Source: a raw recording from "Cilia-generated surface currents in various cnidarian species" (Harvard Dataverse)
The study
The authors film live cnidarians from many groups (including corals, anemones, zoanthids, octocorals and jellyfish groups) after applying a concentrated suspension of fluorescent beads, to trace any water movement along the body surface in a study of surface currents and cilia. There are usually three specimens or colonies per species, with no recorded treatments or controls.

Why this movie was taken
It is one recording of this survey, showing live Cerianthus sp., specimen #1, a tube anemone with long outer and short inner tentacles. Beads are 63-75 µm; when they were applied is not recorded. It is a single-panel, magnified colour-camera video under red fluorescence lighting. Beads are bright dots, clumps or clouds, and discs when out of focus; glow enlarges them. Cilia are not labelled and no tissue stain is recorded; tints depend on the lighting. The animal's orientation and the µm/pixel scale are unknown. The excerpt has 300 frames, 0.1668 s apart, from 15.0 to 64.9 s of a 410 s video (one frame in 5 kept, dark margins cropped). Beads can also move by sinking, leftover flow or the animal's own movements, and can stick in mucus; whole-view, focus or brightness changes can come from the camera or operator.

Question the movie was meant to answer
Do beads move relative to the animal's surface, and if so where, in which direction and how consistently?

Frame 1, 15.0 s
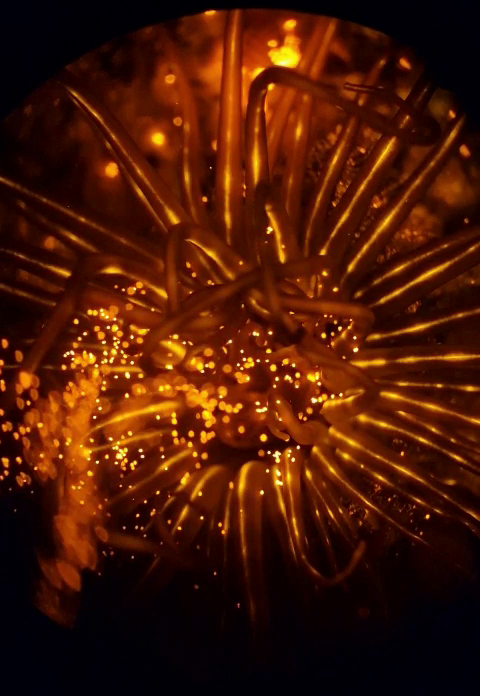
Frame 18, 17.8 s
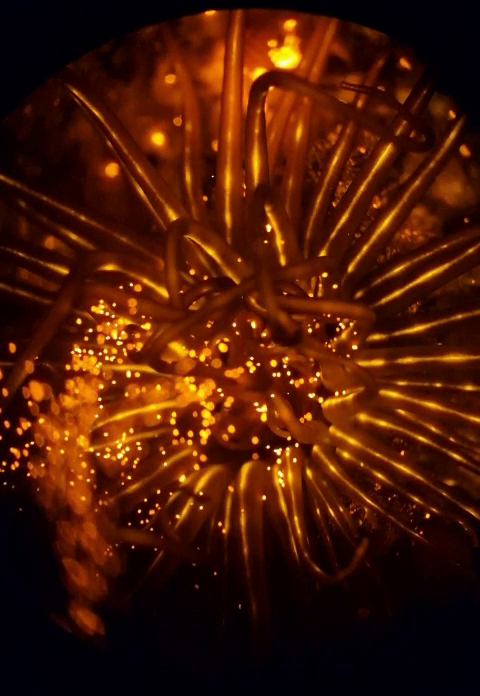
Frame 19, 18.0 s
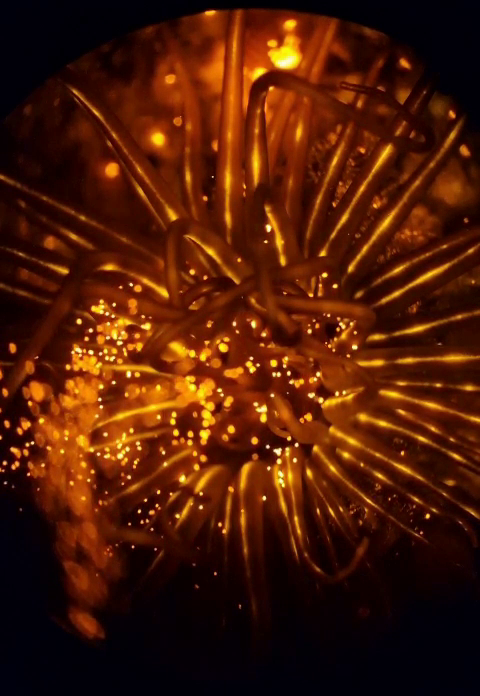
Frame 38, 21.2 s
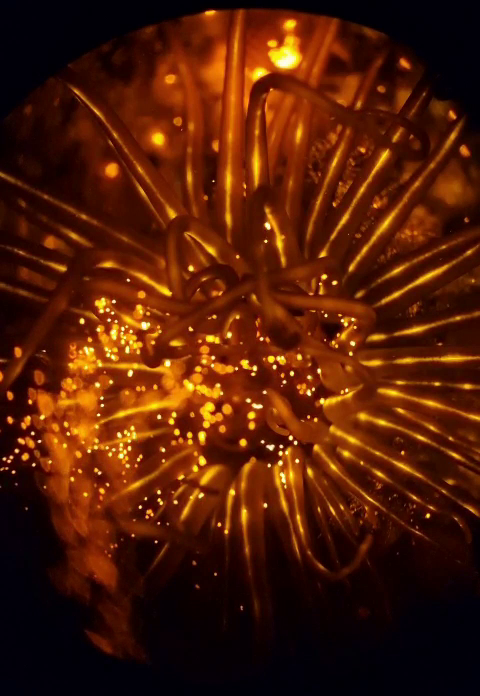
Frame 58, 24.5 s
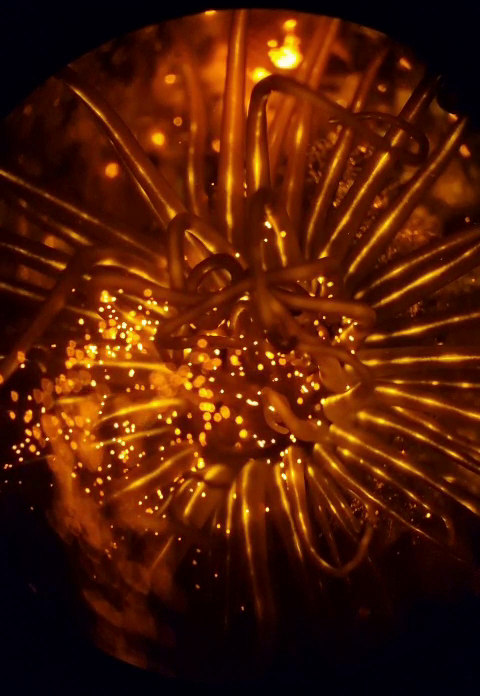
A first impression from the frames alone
Slow inflow near the flank lies under a faster outflow, and some beads pass from one to the other. Seen: sharper beads at the flank edge creep inward in the first half of the excerpt while defocused bodies slide past over nearly still tentacles. From about 38 s some fringe beads enlarge out of focus, slip outward and gain speed. Inference: this is at least part of a recirculating flow, and opposed directions are hard to explain by sinking alone. Known: cilia maintain vortices beside coral tissue. Whether cilia drive this one, or an eddy, convection or mucus does, is not shown. A vortex at the edge of a tube anemone's tentacle crown could recapture particles.

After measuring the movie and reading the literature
Beads creep in while a faster stream leaves
At one edge of a single tube anemone's crown, tracer beads creep slowly inward while out-of-focus beads in front of them stream away about ten times faster; very few beads could be followed between the two, and nothing shows that the animal drives either motion.

The first reader saw two opposed bead motions at the flank of a tube anemone's crown, with some beads passing between them. The weakest part comes first. Of 102 fringe tracks of at least 40 frames, 3 end enlarged and moving outward, and only 1 of 70 that began inward does so. The tracker loses large discs, so this undercounts, but it means crossing is not shown to be common. A bead I first followed through the whole sequence by hand is withdrawn: it overlaps others, and its integrated brightness does not confirm identity.

The two motions themselves are real in this movie. Sharp beads at the flank creep inward at about 2 px/s early on, several times faster than beads resting on tentacles, and this fades to about 0.5 px/s or less. Defocused discs beyond the flank slide away at about 20 px/s, as fast at the end as at the start, with direction swinging between. The method reads zero elsewhere; inserted-disc tests show it would have found a stream there, but usually not a single faint disc. Where no beads were present, water flow cannot be judged.

The best transfer case is a small bead that swells step by step from frame 138 while moving along the edge, merges into a clump, and leaves with it after about frame 186. Another, already blurred, stalls and then accelerates outward. Discs crossing a tentacle stay whole and bright, so they lie on the camera side, and they hold their size in the stream. No disc returned: a closed circuit is not shown.

The cause is untested. Sinking alone fits poorly under the usual downward view: directions are opposed, and a rough scale gives about 350 um/s outward against the authors' sedimentation limit of 1 cm/min. Leftover pipetting flow could explain the fading inflow, not the undiminished outflow. The simplest inference is convection or a dish-scale current with slow water near the tentacles. Separate bead populations remain possible, as does an animal-driven flow.

The source paper says surface flows are missing in Ceriantharia and used one Cerianthus; its staining results name no Cerianthus. This movie does not overturn that, because the fast stream lies off the surface. The nearest flow result I opened describes ciliary overturning in black corals; Porites vortices disappear when cilia are arrested. What is left as new is modest: layered, opposed bead motion beside one tube anemone, cause unknown. A bead-only dish would decide first.

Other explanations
1. Residual pipetting flow, or a gravity current from the dense bead suspension: about 17%. For: inflow fades about fourfold and beads stay concentrated at one flank. Against: outflow is as fast at 60-65 s as at 15 s. Application time unknown.

2. Animal-driven flow (cilia, or slow tentacle and crown movement): about 13%. For: inflow hugs the tissue and lift is at the crown edge. Against: inflow fades while outflow persists; the fast flow is away from tissue; the source reports no current. Staining results in the source name no Cerianthus, so adult cilia are not tested there.

3. Separate bead populations, including buoyancy differences (floaters in a surface drift, others settling): about 13%. For: 69 of 70 initially inward tracks were not seen to turn out; salinity was tuned to near-neutral buoyancy. Against: #417 enlarges and turns as one followed object until it merges; nominal bead density of 1.09 g/cm3 should sink.

4. Sinking alone: about 3%. Under a vertical view it cannot give level motion of about 350 um/s (stated limit 1 cm/min, about 167 um/s) or opposed directions. A horizontal view is not excluded and the scale is rough.

5. Perspective, focus or camera change: about 2%. Sharp beads stay in focus beside enlarging discs.

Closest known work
PMC13111671 (opened, source; nearest for the animal): same recording series; says no surface flow in Ceriantharia. Differs: does not discuss flow above the crown. Left as new: a layered opposed bead motion beside one Cerianthus, driver unknown.

PMC13319206 (opened, passages; nearest for the flow): ciliary flow in black corals moves up toward the mouth, then laterally to the tentacles, with large and counter-rotating vortices. Same: overturning beside a hexacoral polyp. Differs: species and microscale PIV with imaged cilia.

PMC7200650 (opened, passages): Porites vortices of 200-500 um, absent when cilia are arrested. Same: vortices near tissue. Differs: smaller scale, and has the arrest control missing here.

PMC10038146 (search abstract only, not opened): passive recirculation downstream of gorgonians; a non-ciliary route.

PMC12377810 (search abstract only, not opened): inflow and ejected flow in pulsating corals; muscle-driven.

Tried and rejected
Bead A was first taken as a complete inward-to-outward case; this is withdrawn because its identity is lost in overlap and the flux test did not confirm it. Automatic tracking alone cannot settle transfer because it jumps in clusters and loses discs. Pure perspective was rejected because discs move nearly parallel, not radially from the image centre. Cross-correlation zeros in lower-left frames 150-180, lower-mid frames 0-30 and several a check boxes were not read as stopped flow; the synthetic test in one such box failed. Upper-left and left boxes gave weak peaks only (ratios 1.0-1.24) and were not used. Literature searches gave no direct match.

Could processing produce it? Keeping one frame in five does not explain it: at about 20 px/s a disc moves about 3 px per kept frame, well below disc size. Correlation averaging did not create the stream, which is visible in single frames. Two-dimensional projection can make beads at different depths seem to merge, which could fake transfers. The 50 s excerpt of 410 s hides earlier and later fates.

